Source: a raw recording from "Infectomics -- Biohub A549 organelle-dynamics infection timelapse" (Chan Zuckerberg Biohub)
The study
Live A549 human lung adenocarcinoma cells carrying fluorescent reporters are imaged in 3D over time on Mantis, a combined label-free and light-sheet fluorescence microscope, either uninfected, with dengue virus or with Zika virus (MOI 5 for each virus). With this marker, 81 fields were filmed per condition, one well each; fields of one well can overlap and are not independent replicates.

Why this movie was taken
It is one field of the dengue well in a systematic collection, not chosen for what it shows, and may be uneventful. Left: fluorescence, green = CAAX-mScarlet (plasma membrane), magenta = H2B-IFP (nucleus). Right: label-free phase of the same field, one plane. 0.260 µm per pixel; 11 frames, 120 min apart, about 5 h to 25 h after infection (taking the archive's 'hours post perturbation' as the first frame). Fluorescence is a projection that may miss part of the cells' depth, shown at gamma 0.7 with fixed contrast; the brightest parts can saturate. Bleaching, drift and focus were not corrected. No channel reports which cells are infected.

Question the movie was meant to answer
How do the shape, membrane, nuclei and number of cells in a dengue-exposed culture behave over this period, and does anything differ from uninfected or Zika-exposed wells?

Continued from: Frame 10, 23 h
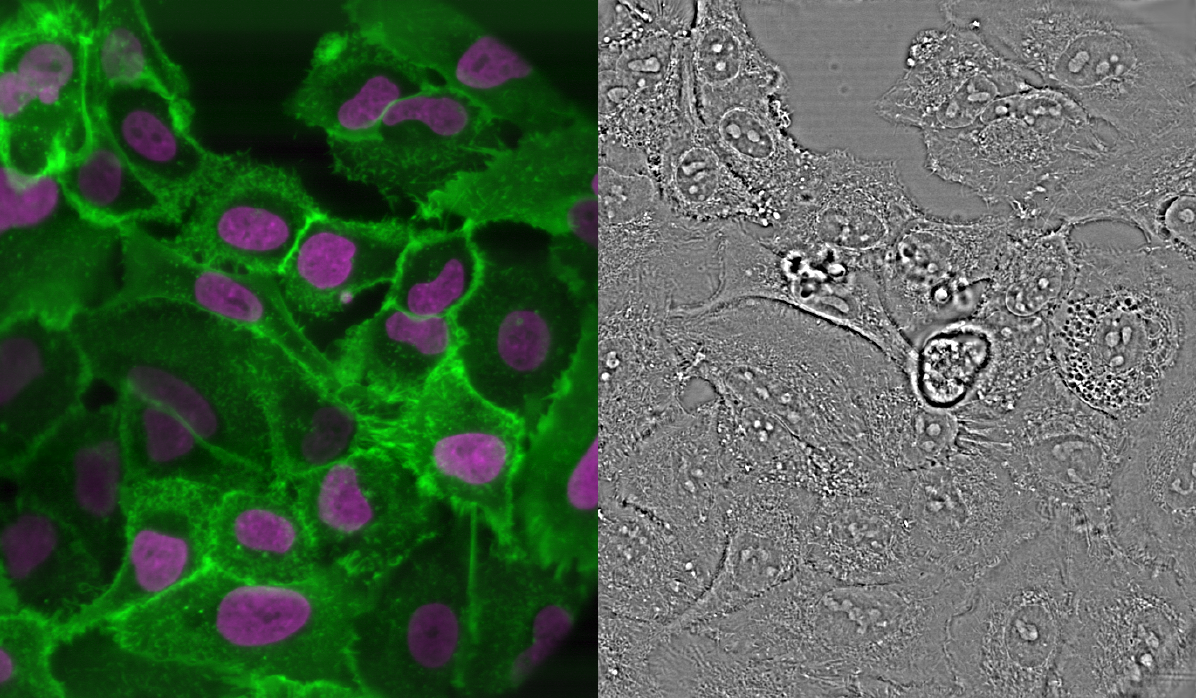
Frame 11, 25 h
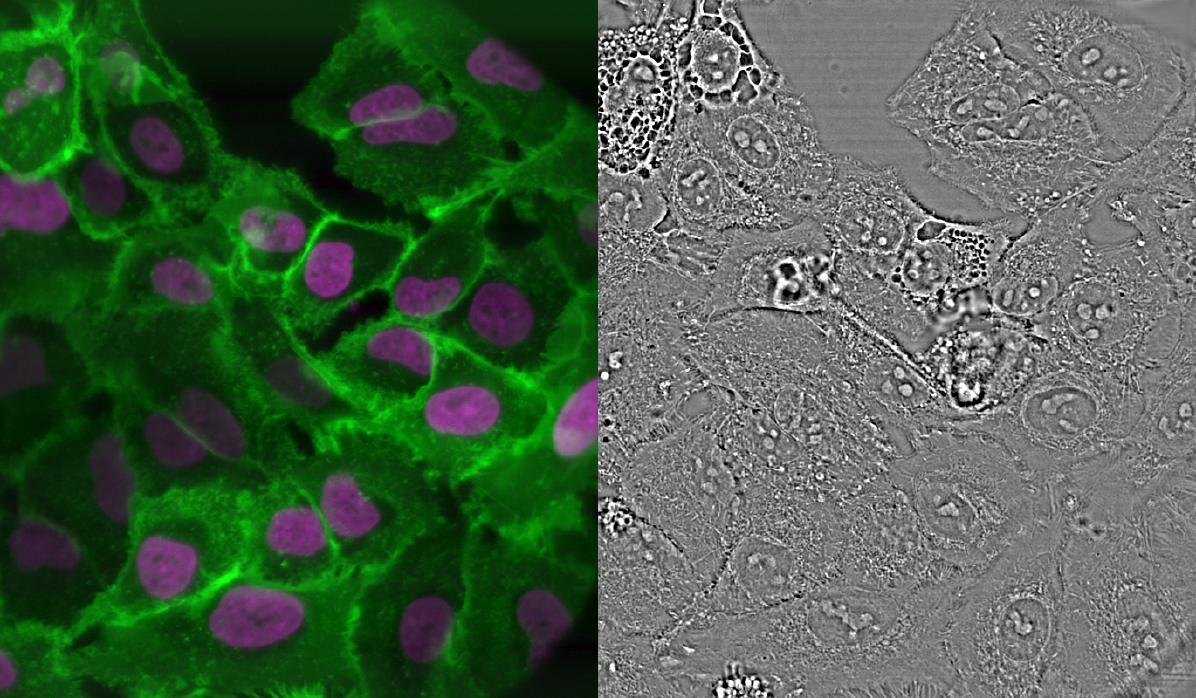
Vacuolation is appearing in more cells, yet it has proved reversible in one. The cell filled with vacuoles at 23 h has lost nearly all of them and keeps a rounder, intact nucleus, so the swelling was not terminal. Two neighbours at the sheet's far corner have meanwhile filled with larger vacuoles, and a gap-edge cell has a smaller cluster. Their nuclei remain intact. Such rapid clearance perhaps favours swollen endolysosomes that shed fluid, though dilated ER remains possible; in Zika-infected cells of other types, vacuoles arise from the ER [PMC9555206]. Dengue, medium change or other stress could trigger this.

The refractile sphere has collapsed into irregular, granular debris without visible H2B, strengthening the case for death. It overlaps one recent daughter, but uptake is unproven. Both daughters have continued to spread, their retraction fibres have largely given way to broad lamellae, and a neighbour has moved in by about 10 µm.

By 25 h, this field combines division, migration and limited death without sheet-wide collapse. Attributing any of it to dengue needs an infection marker and the uninfected and Zika wells.

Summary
A549 cells are adherent, motile epithelial cells that keep contacts while crawling and dividing. From 5 to 15 h, the sheet moved into open substrate: edge cells built and resorbed CAAX-rich ruffles, shortened their tails and formed new contacts. Contracted cells often respread, so most such shape changes were reversible; one at 5 h was probably finishing a division. A granular cluster at 11 h became refractile bodies by 13–15 h, a few with H2B, probably remnants of a cell whose death was not seen. Between 15 and 17 h another cell probably divided, while the debris grew and a neighbour was lost from view. From 17 to 19 h, some margins retracted and a binucleate cell left its place; its fate remains unknown. By 21 h, several daughter pairs had appeared and one cell was pinched in two; its daughters had respread by 23 h. A refractile sphere collapsed into debris between 21 and 25 h, probably dying. Vacuoles filled one cell at 23 h and largely cleared by 25 h, while other cells acquired them. Visible nuclei rose from about 19 to about 31, through division and probably immigration.

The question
For dengue-exposed cells, this movie gives a partial answer. Cells stayed spread and motile, and membrane ruffles and contraction were mostly reversible (5, 11 and 15 h). Most nuclei remained smooth and intact, and division continued (7, 17, 21 and 23 h). Death was limited: one earlier remnant, a possible loss (17 h) and one probable later case (21–25 h). The higher nuclear count cannot be read as proliferation alone, because cells crossed the field edges. Late vacuolation (23–25 h) is the clearest new phenotype. The comparison is suggestive only: no cell filled with such vacuoles was evident in two overlapping uninfected fields through 25 h, whereas two further dengue fields and one Zika field contained vacuolated cells at 23–25 h. This fits a virus-associated, not dengue-specific, change. However, each condition is one well, the uninfected fields are denser, few fields were compared and infection status is unknown.

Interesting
First, vacuolation can be transient: one cell cleared within two hours as others filled. Swollen endolysosomes are my guess; dilated ER, the source reported for Zika in other cells [PMC9555206], is a strong alternative. I am confident of the vacuoles, less of their origin. Staining for LAMP1, an ER marker and dengue NS3 or dsRNA, with faster imaging and PIKfyve or V-ATPase inhibition, would test origin and link to infection.

Second, divisions bunch between 19 and 21 h, with only two probable ones before (5–7 and 15–17 h). Uninfected fields also show mitoses and new daughter pairs at 19–25 h, so a viral delay and release is not required; partial synchrony after plating or medium change, or chance, could explain it. Confidence is low with so few events. FUCCI lineages across all fields and matched mock wells would decide.

Third, two nuclei deep in the sheet stay pressed along a shared CAAX contact from 11 to 25 h. They lay in separate cells about 20 µm apart at 5 h, one of them then paired with a different neighbour, and closed to about 9 µm by 15 h. This makes persistence of a recent sister pair unlikely and suggests that nuclei are drawn toward, or cells overlap at, new contacts. Confidence is moderate for the pairing, low for the cause. Full 3D stacks, continuous tracking and actin or microtubule perturbation would separate these.

